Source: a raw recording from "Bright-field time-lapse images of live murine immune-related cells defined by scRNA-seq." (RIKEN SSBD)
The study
The depositors filmed single live mouse cells in bright field, then isolated each with an automated cell picker and profiled it by single-cell RNA sequencing, which gave each cell its type. One set covers three cell lines (T cell, leukemia, hematopoietic progenitor); another covers primary blood CD4+ T, CD8+ T and B cells.

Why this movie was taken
It is one of many recordings that pair a cell's label-free appearance over time with its sequenced type. This cell was assigned to the leukemia line; the three lines were apparently imaged as a mixture (inferred from the file name). Nikon Ti2-E, 20x objective, transmitted light, one focal plane, no fluorescent marker; grey level is optical contrast and depends on focus. There are 30 frames, 1 min apart, 0 to 29 min. The field is a 32 x 32 µm crop, enlarged 4x from 100 x 100 px (0.08 µm per pixel as shown), so fine detail is limited. The crop appears to be re-centred on the cell, so travel across the dish cannot be read. No treatment or stimulus is recorded; medium, temperature and substrate are unknown. The recording was not chosen for any event.

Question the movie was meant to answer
What do this cell's outline, size and internal texture look like over 29 min, and do they change?

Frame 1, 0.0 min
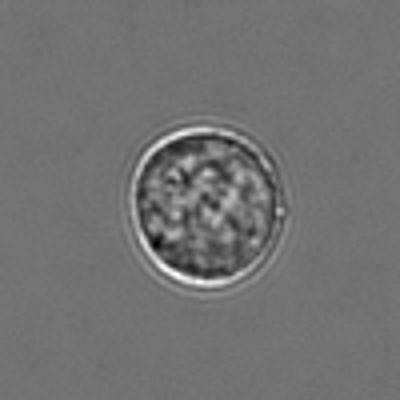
The subject is a single mouse leukemia cell, a type that usually grows in suspension. In such cells, a thin actin-myosin cortex under the plasma membrane sets surface tension and pulls an unattached cell toward a sphere, while local actin growth or weakening of the cortex can push out ruffles or blebs. Leukemia blasts typically have a large nucleus and a narrow rim of cytoplasm that holds the organelles. With no stimulus recorded, the movie probes baseline behaviour: whether this cell holds its shape and volume, and how much its contents rearrange over 29 min, before sequencing assigns its identity.

At the start the cell is rounded and unpolarized, about 12 µm across, with no lamellipodium or uropod, as expected if cortical tension is even and adhesion is weak. The smooth, continuous, refractile edge argues for an intact membrane, although bright field alone cannot prove viability. The interior is mottled throughout, probably from organelles and chromatin that differ in refractive index; no nuclear boundary can be picked out, so rounding for mitosis cannot be excluded. One submicron body sits on the cell margin, and a short stretch of the neighbouring edge looks uneven. These could be a tiny surface protrusion, a vesicle or an attached particle; later frames may separate these.

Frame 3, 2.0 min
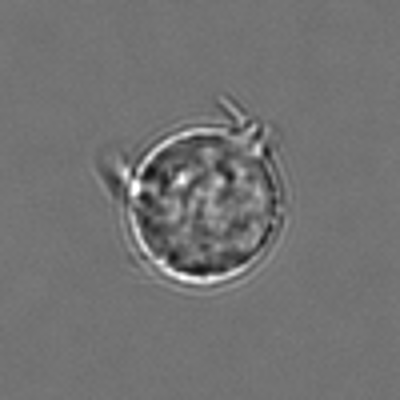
The cell has begun to push out its surface at two separate sites while the rest of the cortex holds the body round at about 12 µm. A faint extension lies just outside one edge at 1 min. By 2 min that region carries a thin, straight process 2–3 µm long above a crumpled patch of margin, and a fan-like projection has appeared on the opposite flank from a highly refractile base. Reaching about 3 µm within roughly a minute fits actin polymerization, and the thin, angular shapes suggest ruffles or folded lamellae, partly edge-on, or filopodia, more than smooth, dome-like blebs. Attached debris remains possible, though it would less readily explain the disturbed margin. Two sites at once argue against a single established front.

Inside, the mottling rearranges from minute to minute, but one refractile granule stays in place from 1 to 2 min. Organelle motion, cell rotation or focus could each contribute. The original marginal body has faded, leaving its identity open.

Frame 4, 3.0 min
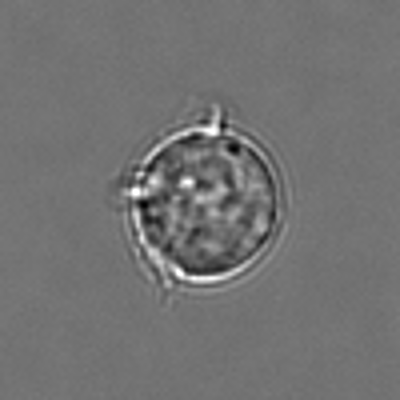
The cell is remodelling its surface protrusions within a minute while the cortex keeps the body round and about the same size. The crumpled margin has smoothed, and a short process about 2 µm long now stands 2–3 µm along the edge from it. The fan on the flank has mostly withdrawn to its refractile base, and a thin new sheet or fibre lies almost tangentially along a slightly flattened stretch of margin further round, where only a small bright spot was present at 2 min.

Such turnover fits ruffles or folded lamellae built by actin assembly and lost by disassembly and retraction, and makes passive debris less likely. The upright process could be new or the old one moved sideways. Whole-cell rotation in the focal plane is a poor explanation, because the inner refractile granule has barely moved.

A dark spot now lies beneath the smoothed margin. It might be a vesicle left by a closing ruffle, but a focus change or existing organelle is equally possible.

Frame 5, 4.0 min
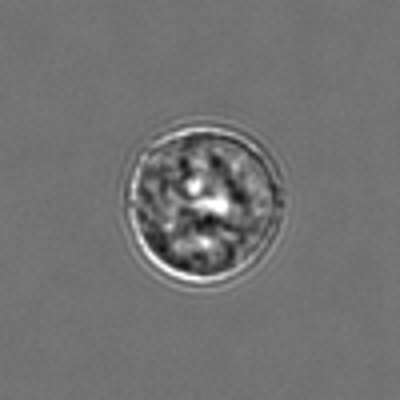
The cell has returned to an almost smooth, round outline at about 12 µm, with no protrusion standing clear of its edge. The upright process, the fan's refractile base and the tangential sheet have all gone from the margin within a minute, leaving two small breaks in the rim on the fan's flank and a doubled, uneven edge on the opposite side. Actin disassembly and cortical pulling could withdraw such thin structures this fast, and the unchanged diameter gives no sign of net swelling or shrinkage.

The interior changed just as abruptly, however: large, strongly refractile patches now lie near the centre. They could be folds on the upper or lower surface, or regrouped organelles. The cell may also have rolled out of plane or shifted in focus, hiding protrusions rather than losing them. A bright granule near its former place argues against a large roll, if it is the same one. The dark submarginal spot is gone, so a lasting vesicle there is unsupported.

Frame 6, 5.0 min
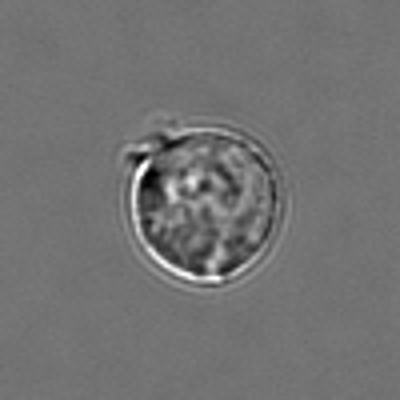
The cell has begun protruding again, on the flank where the earlier fan stood, so the smooth outline at 4 min was a brief pause or a view that hid its protrusions. An irregular, folded projection now reaches about 2 µm beyond the body and spans roughly 4 µm of margin, at one of the two small rim breaks seen a minute ago. Its angular, uneven form again fits an actin-driven ruffle better than a smooth, pressure-driven bleb. Recurrence on this flank may reflect locally persistent actin regulators, but two episodes do not establish a polarity axis.

The large central refractile patches have gone, which favours transient surface folds or a focus change over a stable organelle cluster; a fold could have shifted to the edge, but none can be tracked there. The small granule remains near its former place, arguing against a large roll. Near the opposite pole, a bright streak runs inward from a slight kink in the rim, possibly another fold. The body stays about 12 µm across.

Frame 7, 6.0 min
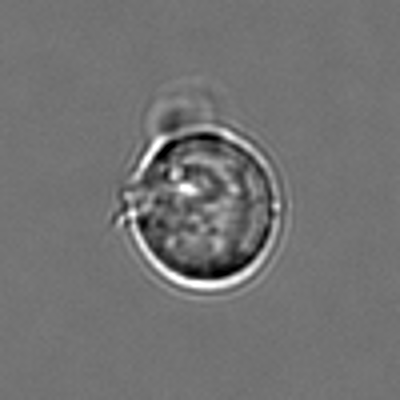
The cell keeps turning over its surface rather than settling on one front. The folded projection of 5 min no longer stands out, and its former site is now a straight, slightly flattened stretch of margin about 4 µm long. A new jagged tuft reaches 1–2 µm outward about 5 µm further along the same flank. Loss of one ruffle and assembly of another, or sideways travel of a single ruffle, would both fit; one-minute sampling cannot separate them.

Beside the flattened stretch, a faint rounded shape about 5 µm wide extends roughly 4 µm beyond the edge, where only a weak trace lay before. It may be a thin lamella or bleb above or below the focal plane, so blebbing should stay open; a drifting particle is also possible.

The inward streak and kink near the opposite pole have gone, supporting a transient fold. A bright elongated patch and curved bands now cross the interior, but the thicker rim suggests a focus shift contributes. Body size shows no clear change.

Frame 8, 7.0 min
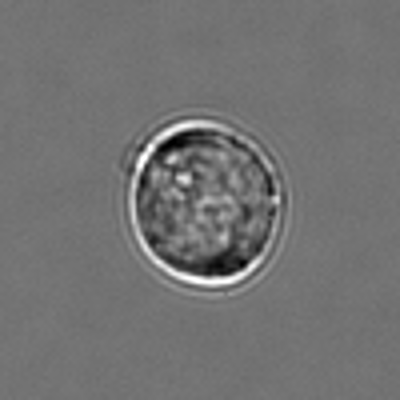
The cell has withdrawn or lost from view both projections of the previous minute and regained a nearly smooth outline, its second such phase after the one at 4 min. The jagged tuft is gone, and the flattened stretch of margin has rounded out. That fits actin disassembly followed by cortical tension restoring the curve, so the flattening was a brief local deformation. Only a faint trace, about 1 µm deep, lies outside the edge there, so a thin fold may remain out of focus.

The large faint shape has also vanished. Rapid retraction would suit a lamella or bleb, but its loss equally allows a particle that drifted away.

Two bright granules keep similar relative positions, and a small spot on the opposite margin persists, so a large roll is unlikely to have hidden the protrusions. The elongated interior patch is now more compact, probably through a lost surface fold or a focus change. Body size shows no clear change, so the cell probably reshapes its surface without a large change in volume.

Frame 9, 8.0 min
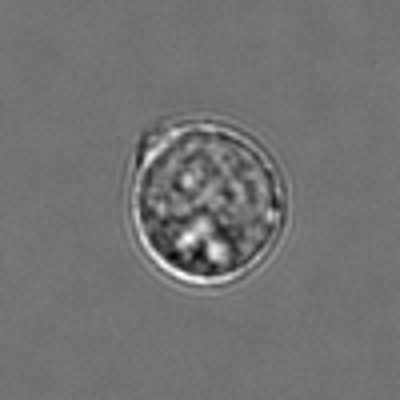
The cell has started protruding again on the flank where folds have repeatedly appeared, so its second smooth phase was also brief. A low, angular projection now stands a little over 1 µm beyond the body and spans about 4 µm, next to or overlapping the faint trace left outside the margin at 7 min. A residual fold may have re-extended or come into focus, or actin may have built a new ruffle. The straightened margin beneath it suggests local deformation of the cortex, and the recurrence strengthens the case for a locally favoured site, though not for a stable front.

Three strongly refractile patches, each about 1–1.5 µm wide, have appeared toward the opposite side of the interior. Surface folds or organelles could produce them, but the thinner rim shows that focus changed too. One granule stays nearly in place, while the spot on the far margin, if the same, has slid about 1 µm, perhaps with the surface or through a slight tilt. The body remains round and about 12 µm across.

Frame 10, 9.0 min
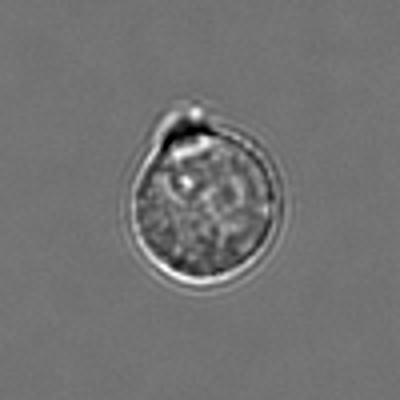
The cell has pushed out its broadest, most strongly refractile protrusion so far on the repeatedly active flank, and this time the body itself is drawn slightly out of round. The low projection of 8 min has given way to a cap about 4–5 µm wide and nearly 2 µm high, centred roughly 3 µm further along the margin. A dense band lies at its base and a rounded tip about 1 µm across at its edge.

The adjoining margin has straightened and runs smoothly into the cap, which argues against an attached particle. Actin could be building a thick ruffle or short pseudopod, perhaps by sideways spread of the earlier fold. The smooth outer contour also allows a pressure-driven bleb where the cortex is weak.

The three interior patches have vanished, making transient surface folds or focus more likely than stable organelles. The inner granule and a far-margin spot stay close to their former places, so a large roll is unlikely. The main body remains about 12 µm across.

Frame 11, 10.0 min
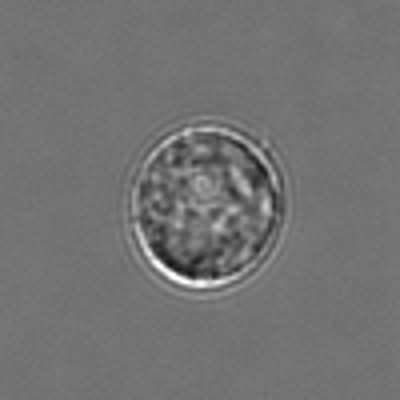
The cell has withdrawn, or turned out of view, its largest protrusion within a minute and regained a nearly round outline, its third smooth phase. Only a tiny bead in the rim remains near the former cap, and the straightened margin beside it has curved again. That recovery suggests a reversible deformation, with cortical tension restoring the curve once the protrusion collapsed. Actin disassembly with myosin pulling could empty a ruffle or short pseudopod this quickly; blebs in other cells can also retract within a minute or two as their cortex re-forms, so both remain possible.

The bright granule that argued against a large roll is no longer distinct; faint concentric rings about 1.5 µm away could be its defocused image. The far-margin spot persists, but a roll about an axis near it could have carried the cap above or below the focal plane. An elongated patch now lies inside that flank, and a faint speck sits just outside the rim, both of uncertain origin. The body stays about 12 µm across, without evident net swelling or shrinkage.

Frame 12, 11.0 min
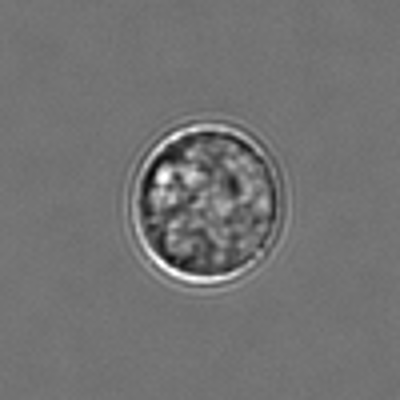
The cell has stayed round and its edge has become smoother still, so this quiet phase at the margin now spans two consecutive frames, whereas those at 4 and 7 min each filled only one. The bead in the rim, the outside speck and the breaks in the edge seen at 10 min are gone, leaving a nearly even margin with one new small bead and notch. Cortical tension probably keeps the rim taut, but a smooth rim does not show that the whole surface is quiet, because a fold above or below the focal plane would leave this outline unbroken.

The interior has changed far more than the outline. A strongly refractile cluster about 4 µm across now lies inside one flank, and a dark oval about 1.5 µm long sits near the former elongated patch. Folds on the upper or lower surface, or regrouped organelles, would fit. The rim has kept the width it had a minute ago, so a focus shift of the whole cell is a weak explanation, though a small one is not excluded. With the far-margin spot no longer distinct, no reliable landmark excludes a roll that hides protrusions. The diameter remains about 12 µm, without evident net swelling or shrinkage.

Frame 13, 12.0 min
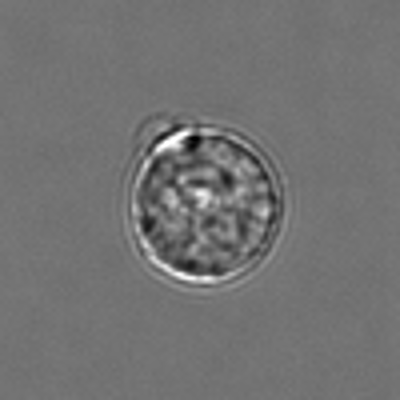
The cell has ended its two-frame quiet phase by deforming its surface again, along a stretch of margin that was smooth at 11 min. A highly refractile band about 3.5 µm long now lies along a flattened part of the edge, and a faint rounded contour bulges roughly 1.5–2 µm beyond it. A pale dome outside a dense base could be a bleb, with membrane pushed away from the old cortex by internal pressure. A thin actin-built lamella or ruffle, partly out of focus, would look similar. The dark spot about 1 µm wide beside the band may be part of the same fold.

The refractile cluster inside this flank has dispersed or gone out of focus. It may have been a surface fold that has shifted to the edge, but the link is a guess. The dark oval has moved only about 0.5 µm and a bright patch near the far margin persists, so a large roll over this minute is unlikely. The body remains about 12 µm across.

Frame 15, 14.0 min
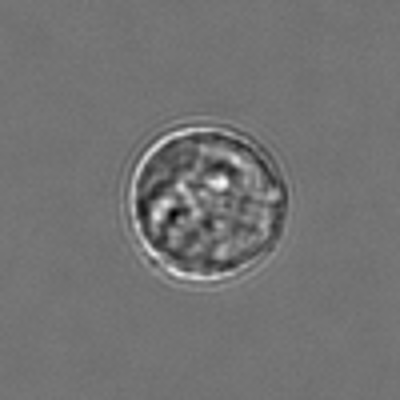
The cell lost its margin fold within a minute, then began deforming the surface about a third of the way round the body. The refractile band and pale dome are gone at 13 min, and the flattened edge has curved back, so cortical recoil again follows withdrawal or loss from view. A small bead in the rim at 13 min now marks one end of a low, smooth swelling about 5 µm long and 1 µm deep. The swelling's rounded contour over an inner line would suit a shallow bleb filling where the cortex loosened, but a flat actin-built lamella remains possible. The change of site suggests the cell has no single fixed front.

A refractile patch with a dark core, 2–3 µm across, has appeared inside the opposite flank, probably a surface fold or an organelle group. The bright central granule, if it is the same one, has shifted about 1 µm per minute while the dark oval moved less, hinting at internal rearrangement or a modest tilt. The body stays about 12 µm across.

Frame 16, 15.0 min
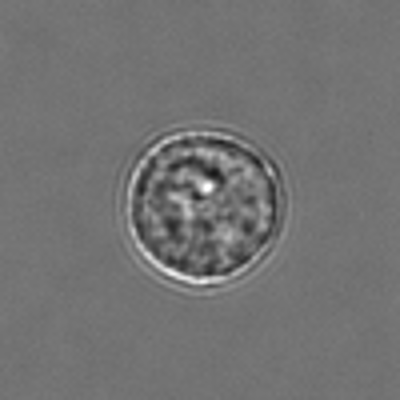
The cell has drawn most of the low swelling back within a minute and is again nearly round, so this deformation was as brief as the earlier ones. The margin there now follows the body's curve. Only a short refractile thickening with a slight shoulder remains, about 2 µm along the margin from the former bead, perhaps a residual fold. A shallow bleb retracting as actin and myosin rebuild its cortex would fit, but so would a collapsing flat lamella. A small break in the rim on another flank has also closed.

Inside, the patch with the dark core has lost its contrast, which favours a transient surface fold or regrouping over a stable organelle group. The bright granule is more compact and, if it is the same one, has moved about 0.9 µm back across the cell relative to the outline. A shift of that size allows a modest tilt or active organelle transport, but not a roll large enough to have hidden the swelling easily. The body remains about 12 µm across, with no evident net volume change.

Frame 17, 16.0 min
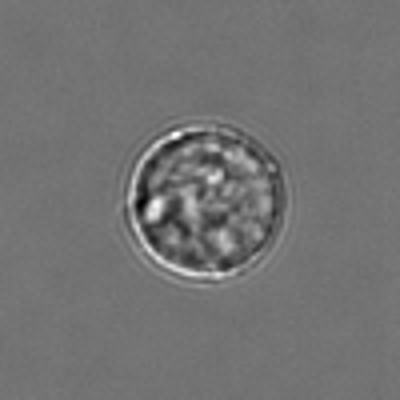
The cell stays nearly round without a new large protrusion, but its surface has not fully relaxed. The thickening left by the swelling has become a compact bead under 1 µm wide at a slight corner, and the adjoining margin is straighter and broken into faint segments. Because the bead stays close to the same place relative to the cell outline, a residual fold or small actin-rich patch seems more likely than drifting debris. Another small refractile spot has appeared on the rim about a quarter of the way round, perhaps a new fold.

The interior changed more. A strongly refractile oval, about 2 by 1.3 µm, has appeared inside the flank roughly opposite the bead, separated from the rim by a dark band. A surface fold seen face-on, a vesicle or an organelle group could produce it, and a focus change may contribute. The central granule, if the same one, is dimmer and displaced about 0.6 µm, so a modest tilt is possible but a large roll is not supported. The body remains about 12 µm across.

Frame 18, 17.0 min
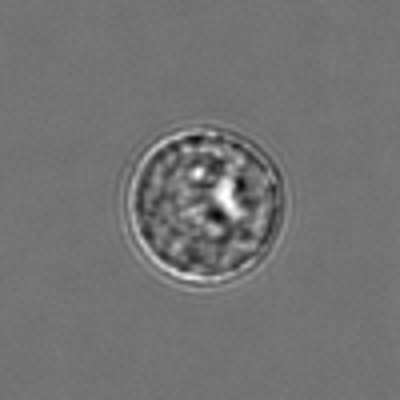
The cell has let its margin relax while a strong refractile structure appears over the body, as it did at 4 and 11 min. The bead has flattened into a faint streak in the rim, the other rim spot has gone from its place, and only the slightly straightened edge beside the old bead remains. Well inside the outline, a bent ridge about 3.3 µm long and 1 µm wide now lies between two dark spots. A ruffle or fold on the upper or lower surface, seen face-on, would probably look like this and could form within a minute; in other cells, actin assembly on the upper surface raises sheet-like ruffles (PMC8042924). Clustered organelles remain possible, but the rim has kept its width since 16 min, so a focus shift of the whole cell is a weak explanation. The refractile oval has vanished about 6 µm away, with nothing to link it to the ridge.

The granule, if the same one, has shifted about 1.4 µm, allowing a tilt. The smooth margin and the prominent ridge together suggest that surface activity can continue out of sight of the rim. The diameter remains about 12 µm.

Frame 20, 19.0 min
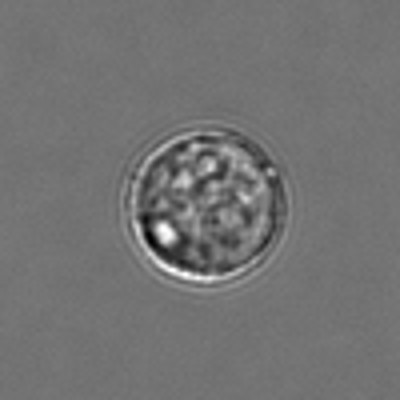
The cell has let the bent ridge over its body go within a minute, as expected for a transient surface fold, while a bead has re-formed on the flank that held the earlier one. This bead stands out at 18 min and is smaller at 19 min, shifted by no more than about 0.5 µm. Return to the same place suggests a lasting fold, tuft or attached particle that changes shape or focus. A second rim spot at 18 min is gone by 19 min.

By 19 min a low grey crescent, about 1 µm deep, borders that flank beyond an inner line. It may be a shallow bleb or flat lamella, although focus can also double an edge.

On the opposite flank, a refractile oval about 2 µm long now lies behind a dark submarginal band, roughly 2 µm along the flank from the oval of 16 min. That offset is about the oval's own length, so it could be a new fold on a flank that folds repeatedly, or one vesicle or organelle group that has moved and drifted through focus. The bead and granule, if the same, argue against a large roll. Diameter remains about 12 µm.

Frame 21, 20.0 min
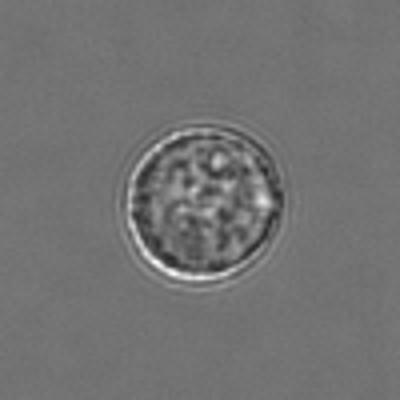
The cell has pulled most of its shallow crescent back toward the body, but the same flank is still deformed. The outer edge there now meets at a slight blunt corner below a straighter stretch of margin. A bright spot about 1 µm wide sits just inside the corner, next to a dark patch. A collapsing lamella or bleb bunching into a small fold would fit, as would a new ruffle starting there. The rim bead is no longer distinct; the new spot lies over 2 µm along the margin, so the bead may have slid or folded inward, or the two may be unrelated.

On the opposite flank the refractile oval has vanished within a minute, as the one at 16 min also did, while the rim stays smooth. Two short-lived ovals at slightly different places fit repeated folding of the surface there better than one fixed body, although a moving structure drifting through focus would look similar. A bright granule in the interior, if the same one, has shifted about 1 µm relative to the outline, allowing a modest tilt. Diameter remains about 12 µm, with no evident net volume change.

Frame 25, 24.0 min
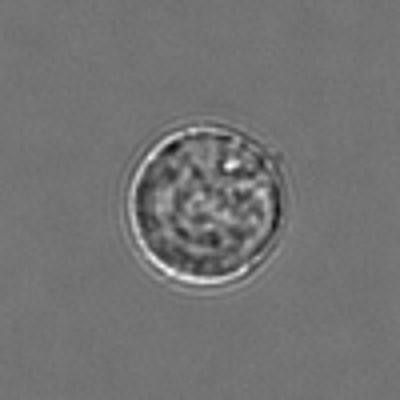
The cell took the corner seen at 20 min through another brief cycle of protrusion, then shifted its surface disturbance along the same flank. At 21 min the bright spot there had become a strongly refractile band 2.5–3 µm long beneath a low dark cap, favouring a newly forming fold or bleb over simple collapse of the old crescent. By 22 min only a shallow double edge remained, between two beads about 3.5 µm apart, and at 23 min the beads were indistinct. A low bleb drawing back as its cortex contracts would fit, as would a flattening actin ruffle. At 24 min the adjoining margin is broken and carries a tiny outward speck, possibly a new ruffle or the old fold displaced.

A bright granule, probably a vesicle or dense organelle, can be followed throughout. Its net shift of only about 1 µm argues against a large roll hiding the cap, although its brightness varies with focus. The body remains about 12 µm across.

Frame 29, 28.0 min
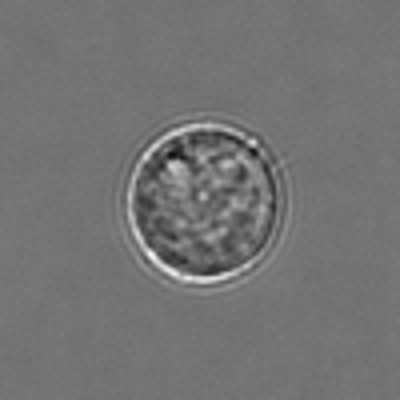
The cell paused, then folded its margin again on the repeatedly active flank and let that fold go within a minute. The broken edge smoothed by 25 min, leaving one bead that shifted less than 1 µm through 26 min. At 27 min an angular flap with a refractile base about 1.5 µm long stood beside it, joined to the bead by roughly 3.5 µm of straightened margin. Its jagged form favours an actin-driven ruffle over a bleb. By 28 min the margin has rounded again, probably by cortical recoil, leaving a bead about midway between the flap and the earlier bead. It may be their gathered remnant, or the earlier bead carried nearly 2 µm along the margin with the moving surface. A faint hair-like trace outside the same flank at 28 min may be a thin retraction fibre or filopodium, but it is near the limit of detection.

On the opposite flank, a strong refractile patch at 26 min disappears at 27 min and a weaker one lies about 1.4 µm away at 28 min, consistent with repeated surface folding or an organelle group drifting through focus. The granule becomes hard to identify after 24 min, so it no longer rules out a roll. Diameter remains about 12 µm.

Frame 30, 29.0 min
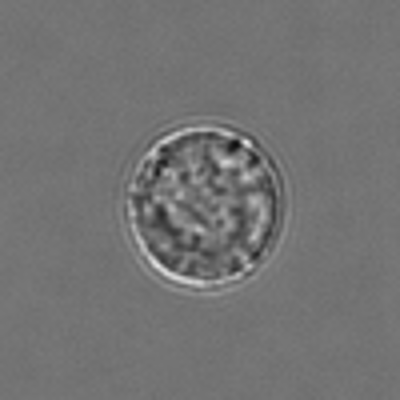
The cell ends the recording round, at about 12 µm, but its surface is still uneasy. No protrusion stands clear of the edge. On the flank that has been active since 14 min, a bead persists within about 1 µm of its place at 28 min, now between two dark spots, which fits a residual fold better than passing debris. The bead has crept about 3 µm along the margin since 25 min, in the same direction each minute, so it may be riding on a moving surface. The rim has also broken into segments on the opposite flank, and a new small bead marks a third site. Inside another stretch of margin, a refractile arc about 3.5 µm long has strengthened. It may be a surface fold seen face-on or grouped organelles; the dimmer rim leaves room for a small focus change, although rim width and texture grain are unchanged.

Over 29 min the cell kept its size, with no division or lasting polarity. Cortical tension probably restored the round shape after each brief ruffle or low bleb. Protrusion favoured one sector until about 12 min and another afterwards, without forming a stable front, and the interior varied too much from minute to minute to measure organelle movement in general.

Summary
This rounded, apparently weakly attached leukemia cell repeatedly deforms its surface and recovers. Cortical actin and myosin probably hold the body as a sphere about 12 µm across, while local actin assembly, or pressure where the cortex weakens, pushes out ruffles or low blebs. The cell began nearly smooth at 0 min, then extended thin processes at two sites by 2 min. Angular folds followed at 5 and 6 min, and the broadest cap at 9 min. Between episodes it looked nearly smooth at 4, 7 and 10–11 min, usually within a minute. That speed fits ruffle collapse and also bleb retraction, which takes 1–2 min in other cells (PMC4632591). After another fold at 12 min, activity shifted about a third of the way round. Most later deformations were low swellings or beads (14–24 min), with one jagged flap at 27 min. One sector dominated at 5–12 min and another afterwards. The cell ended round at 29 min, with no division or lasting front.

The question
The movie answers this partly. Outline is answered best: the body stays round, but its margin changes repeatedly. Compare the smooth margin at 11 min with the tuft and flattened edge at 6 min, and the cap at 9 min. Size is steady: the fitted diameter stays between 11.7 and 12.2 µm. That rules out a large change in visible diameter, but one focal plane cannot measure volume. Texture stays mottled while refractile patches come and go, most strongly at 4 and 17 min. These patches do not track the width of the rim, which thickens at 6–7 min, so a focus shift of the whole cell is a poor sole explanation. Surface folds, organelle motion and rolling still cannot be separated. Other cells assigned to this line differ: one from the same plate is smaller, about 10 µm, and makes similar brief folds on a round body; another deforms more strongly; a third is elongated and polarized. Rounded folding is therefore one of several states of the line.

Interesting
1. The active sector appears to move. Both sectors protruded at 2–3 min, then activity concentrated on one at 5–12 min and the other from 14 min, so cortical regulators may persist locally and relocate. Slow turning could contribute: the bright granule, if the same, ended over 4 µm from its start by 24 min, toward the later sector. Against simple turning in the focal plane, a marginal spot reappeared near the same place at 0, 6–7 and 13 min. Confidence is low to moderate. Actin and membrane reporters, imaged in 3D with a fixed surface landmark, would test this.

2. Protrusions seem smaller later. Early ones often reached 2–3 µm, whereas most after 12 min were about 1 µm or less, apart from the 27 min flap at about 1.4 µm. The cell may be settling after handling, or its later protrusions may lie out of plane. Confidence is low, and a cell from the same plate still protruded at 29 min. Longer 3D recordings of many cells, starting at different times after plating, would separate these.

3. A faint rounded shape about 5 µm wide appeared beside the cell at 6 min and was gone by 7 min. A weak trace at that place at 5 min and the flattened margin next to it favour a defocused lamella or large bleb over a passing particle. A fainter pale shape also stood briefly beside a bead on the rim of another cell of the line. Confidence that it belonged to the cell is moderate. Membrane and actin labels at one-second intervals would show continuity and distinguish a ruffle from a bleb.

